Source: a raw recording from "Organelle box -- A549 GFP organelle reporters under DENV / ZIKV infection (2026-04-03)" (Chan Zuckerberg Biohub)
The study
Live A549 human lung adenocarcinoma cells, each well carrying one GFP-tagged organelle marker (LAMP1, NCLN, PNPLA2, RPL36, GOLGA2 or MAP1LC3B), were imaged in 3D every 6 h on a spinning-disk confocal, uninfected (two replicate wells) or infected with Dengue or Zika virus.

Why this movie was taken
It is one of 9 fields from the Zika virus well (D4) with the RPL36 marker, part of a collection pairing organelle reporters with label-free images under infection. It was not chosen for what it shows and may be uneventful. Left panel: GFP-tagged RPL36 (a marker for ribosomes), maximum projection that may not span the full cell depth, gamma 0.7, brightest parts can saturate. Right panel: label-free phase of the same field, one plane. Four frames at 0, 6, 12 and 18 h after the first frame; filming began a few hours after virus was added (exact delay and dose not given). Scale 0.352 µm per pixel. No channel reports which cells are infected. Cells can move, divide or detach unseen between frames; bleaching, drift and focus are uncorrected. Uninfected and Dengue movies share the marker, layout and fixed contrast; fields of one well may overlap and are not independent replicates.

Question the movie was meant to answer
Does the distribution or brightness of the RPL36 signal, or the appearance and number of the cells, change over 18 h in a Zika-virus-infected well, and if so, how and when?

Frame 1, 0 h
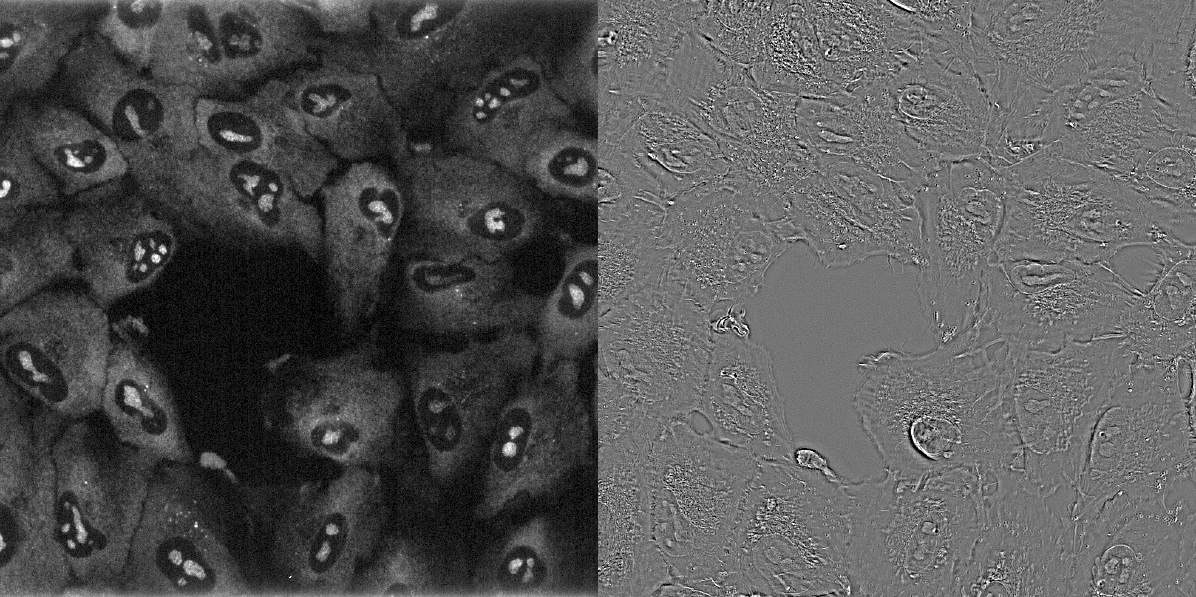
These A549 lung carcinoma cells display both ends of their ribosome production line. RPL36, a large-subunit protein, is made in the cytoplasm, imported into the nucleus and built into pre-60S particles in the nucleolus, then exported for translation. The tag accordingly marks compact nucleoli, one to several per nucleus, inside dark nucleoplasm, where little of the protein lingers, and a dimmer, fairly even cytoplasm filled with mature ribosomes.

Zika virus depends on this machinery: its RNA genome is translated by host ribosomes at the ER, and in other work infection remodels the ER around the nucleus, suppresses host translation and can kill cells. The movie therefore asks whether ribosome assembly, ribosome distribution or cell survival changes.

For now, the cells look largely healthy and active. They form a spread, nearly continuous sheet around a cell-free gap, with granular cytoplasm in phase and thin margins reaching into the open space. Large, lobed nucleoli suggest ongoing ribosome production, though tag intensity does not measure its rate. A few compact bodies at the gap edge may be dying cells or fragments. Several nuclei are indented; Zika replication sites can do this, but so can ordinary A549 shape variation, so infection cannot be assigned here.

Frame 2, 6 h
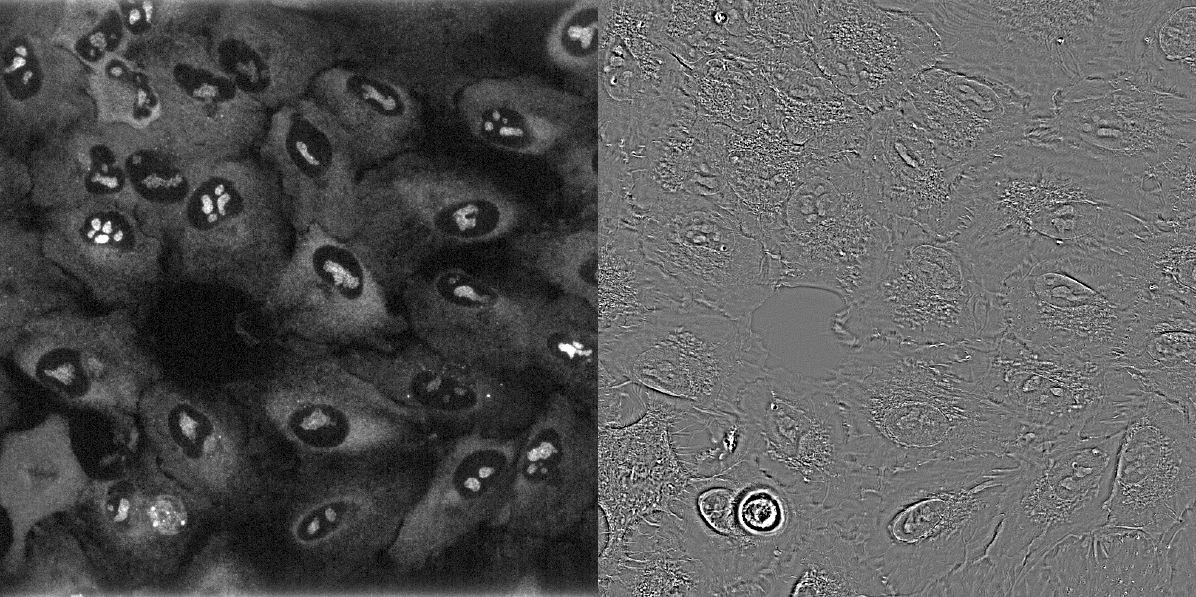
The sheet is still behaving like motile epithelium: neighbouring cells have spread and migrated inward, cutting the gap to roughly half its former width and a third of its area, so any infection has not stopped cell movement. Cells also still enter division. At lower left a cell has lost its nuclear outline and nucleoli and fills evenly with RPL36 except for a dark bar about 10 µm long, as expected of a metaphase plate excluding ribosomes. Its withdrawn edges trail thin retraction fibres, so the small openings beside it mark mitotic retraction rather than cell loss. Interphase neighbours keep large, lobed nucleoli, so ribosome assembly has not broadly collapsed.

More suggestive of infection, in at least two cells bordering the gap RPL36 forms a soft patch beside the nucleus, one seated in a nuclear indentation. Zika gathers remodelled ER beside the nucleus in other cells, but thicker perinuclear cytoplasm could look the same, and soft patches appear in uninfected A549 cells too. One nucleus at upper left is already a bent string of lobes around bright cytoplasm.

Near the dividing cell, a rounded, refractile body carries bright RPL36 puncta and no recognisable nucleoli. The clumped signal is unlike the even mitotic one, so it is probably a dying cell; one death does not implicate the virus.

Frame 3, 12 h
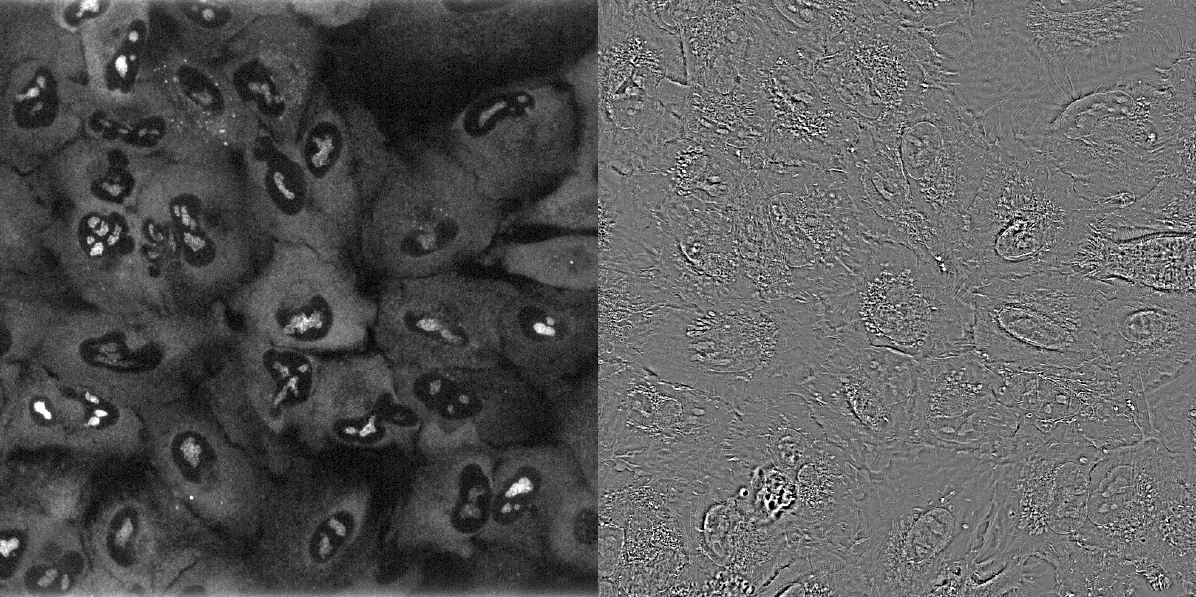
The sheet has closed its gap: neighbouring cells now meet across it, so migration and adhesion still work well into the time course. Division probably continues too, since a cell at the right edge has no visible nucleus, evenly spread RPL36 and drawn-in sides with retraction fibres, opening slits beside it. Ribosome assembly is not visibly shut down either; RPL36 still fills large nucleoli.

What has changed is nuclear shape. More nuclei are notched, lobed or bent. Of the two 6 h perinuclear patches, the one below the gap has largely faded, but the other probably persists: a nucleus in that position now curves around a pocket of RPL36-bearing cytoplasm. Another cell holds a rounded patch between two nucleolus-bearing nuclear parts. In Zika-infected astrocytoma cells the ER condenses beside the nucleus between 12 and 24 h and bends it into a bean shape (PMC8699624), so replication sites are plausible here. Crowding or migration could also bend nuclei, and a cluster of small nuclear pieces between two larger nuclei could be a division error or extreme lobing.

The rounded cell at lower left is now irregular debris without its bright RPL36 signal, consistent with death and lysis. Widespread death is not evident.

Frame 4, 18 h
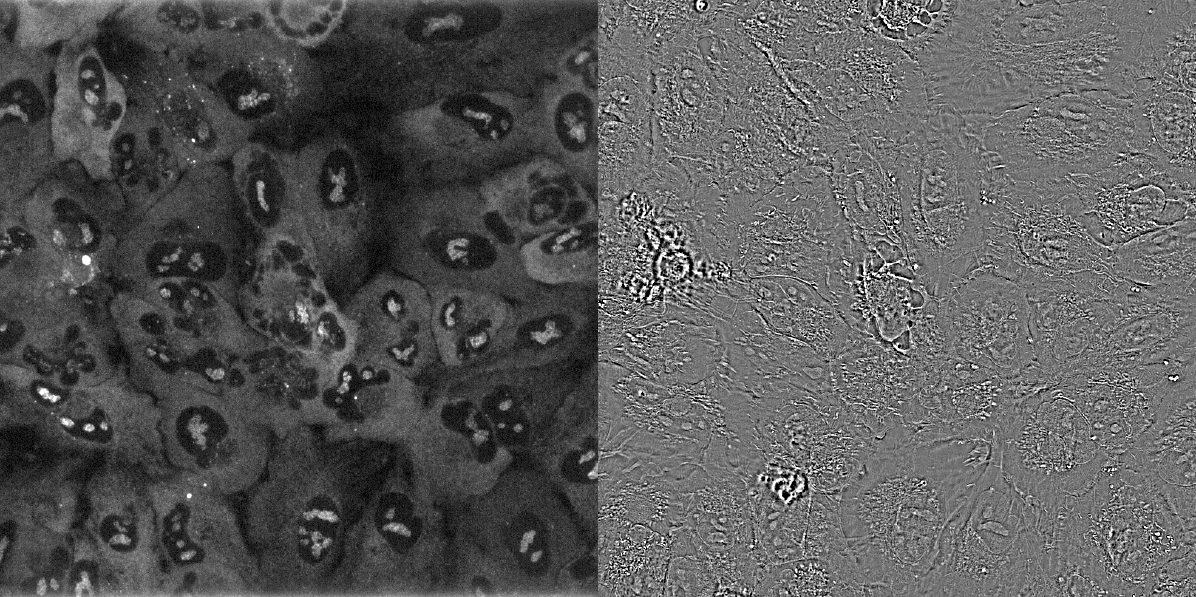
Nuclear architecture now breaks down in a subset of cells, the strongest change of the movie. In at least five, the nucleus has become a cluster or ring of small RPL36-poor lobes around ribosome-bearing cytoplasm, several without a clear nucleolus. So many cells changing within 6 h makes an isolated division error less convincing. Condensed ER at Zika replication sites probably deforms some of these nuclei, but a wave of faulty mitoses is a real rival: Zika raises the share of multipolar spindles in HeLa cells (PMC5303270), and dividing cells were present earlier.

A second kind of damage has appeared. A cell near the former gap, one at the top edge and one at the right hold dark compartments that exclude RPL36 as fully as nucleoplasm, yet have sharp, refractile borders and smooth interiors in phase and lack nucleoli. These are probably swollen vacuoles rather than nuclear pieces; the cells at the former gap and at the right still contain recognisable nuclei. Zika can fill infected cells with ER-derived vacuoles before a paraptosis-like death (PMC6971992), though nothing here identifies the membrane.

At left, refractile debris with bright RPL36 clumps marks a new probable death. Neighbours keep large nucleoli within a closed sheet, so damage is patchy. Nucleoli dim by about 15%, but the cytoplasm around them dims about as much, favouring bleaching or a change in focus over a selective nucleolar loss.

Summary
RPL36 is built into large ribosomal subunits in the nucleolus and exported to the cytoplasm, so the tag shows both assembly sites and the mature ribosome pool. At 0 h the A549 cells formed a spread sheet around a gap, with large, lobed nucleoli and even cytoplasmic RPL36. Neighbours cut the gap to about a third of its area by 6 h and closed it by 12 h, so migration and adhesion still worked. Cells also kept dividing: a metaphase-like cell was present at 6 h and a second probable mitosis at 12 h. A rounded cell at 6 h became debris by 12 h, and a second probable death appeared by 18 h. Notched and bent nuclei became more common at 12 h. At 18 h several had become clusters or rings of small lobes around ribosome-bearing cytoplasm, and three cells held smooth, sharply bordered compartments that are probably vacuoles. Most neighbours kept coherent nuclei and nucleoli. Zika-remodelled ER would fit this delayed, patchy pattern: in astrocytoma cells it condenses beside a bean-shaped nucleus between 12 and 24 h (PMC8699624). But the movie shows neither ER nor virus, and abnormal mitosis remains a strong alternative.

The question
Partly answered. RPL36 distribution changes in a subset of cells: modest nuclear distortion at 12 h, then multilobed or fragmented-looking nuclei and RPL36-free vacuole-like compartments at 18 h. Of two perinuclear patches at 6 h, one faded and one probably persisted in a nuclear hollow. Cytoplasmic brightness shows no consistent field-wide shift; nucleoli dim by about 15% from 12 to 18 h along with the cytoplasm around them, as bleaching or focus could cause. Phase shows the gap closing, two probable deaths and refractile compartments, but no obvious net cell loss, in keeping with wild-type A549 cultures that kept their confluency for 6 days after low-dose Zika (PMC7349056). Attribution to Zika is unanswered because infected cells are unmarked. Two uninfected fields also contain lobed, paired and indented nuclei and mitoses, so those alone are not evidence of infection, but no similarly vacuole-packed cell was seen there. Of two other Zika fields, one had a similar lobed, vacuolated group at its edge by 12 h and otherwise mostly compact nuclei; the other showed no comparable group. These few fields, possibly overlapping, cannot give a rate.

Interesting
1. Nuclei become rings or clusters of lobes between 12 and 18 h. The change is clear; its cause is not. Expanding ER could deform one intact nucleus, or failed mitosis could make many micronuclei; Zika is reported to cause multipolar spindles in HeLa cells (PMC5303270). Imaging DNA, lamin and tubulin every few minutes, then staining for dsRNA or NS3, would separate these; blocking mitotic entry should prevent only the second.

2. Dark compartments at 18 h are of two kinds. Some are faint in phase and may carry nucleoli, so are probably nuclear lobes; others are smooth, refractile-edged and lack nucleoli, so are probably vacuoles. I am moderately sure of the split. An ER-lumen or NCLN reporter with a DNA stain in full 3D stacks would test whether the second kind are the ER-derived vacuoles described for Zika (PMC6971992).

3. A cell at upper left carries scattered bright cytoplasmic puncta at 12 h, and similar puncta are there at 18 h. Other cells have such puncta at 0 h, as do uninfected cells, so they need no virus. They could be ribosomes entering autophagy, tag aggregates or autofluorescent lysosomes. My confidence in any one is low. LAMP1 and LC3 co-imaging, untagged controls and bafilomycin treatment would help.

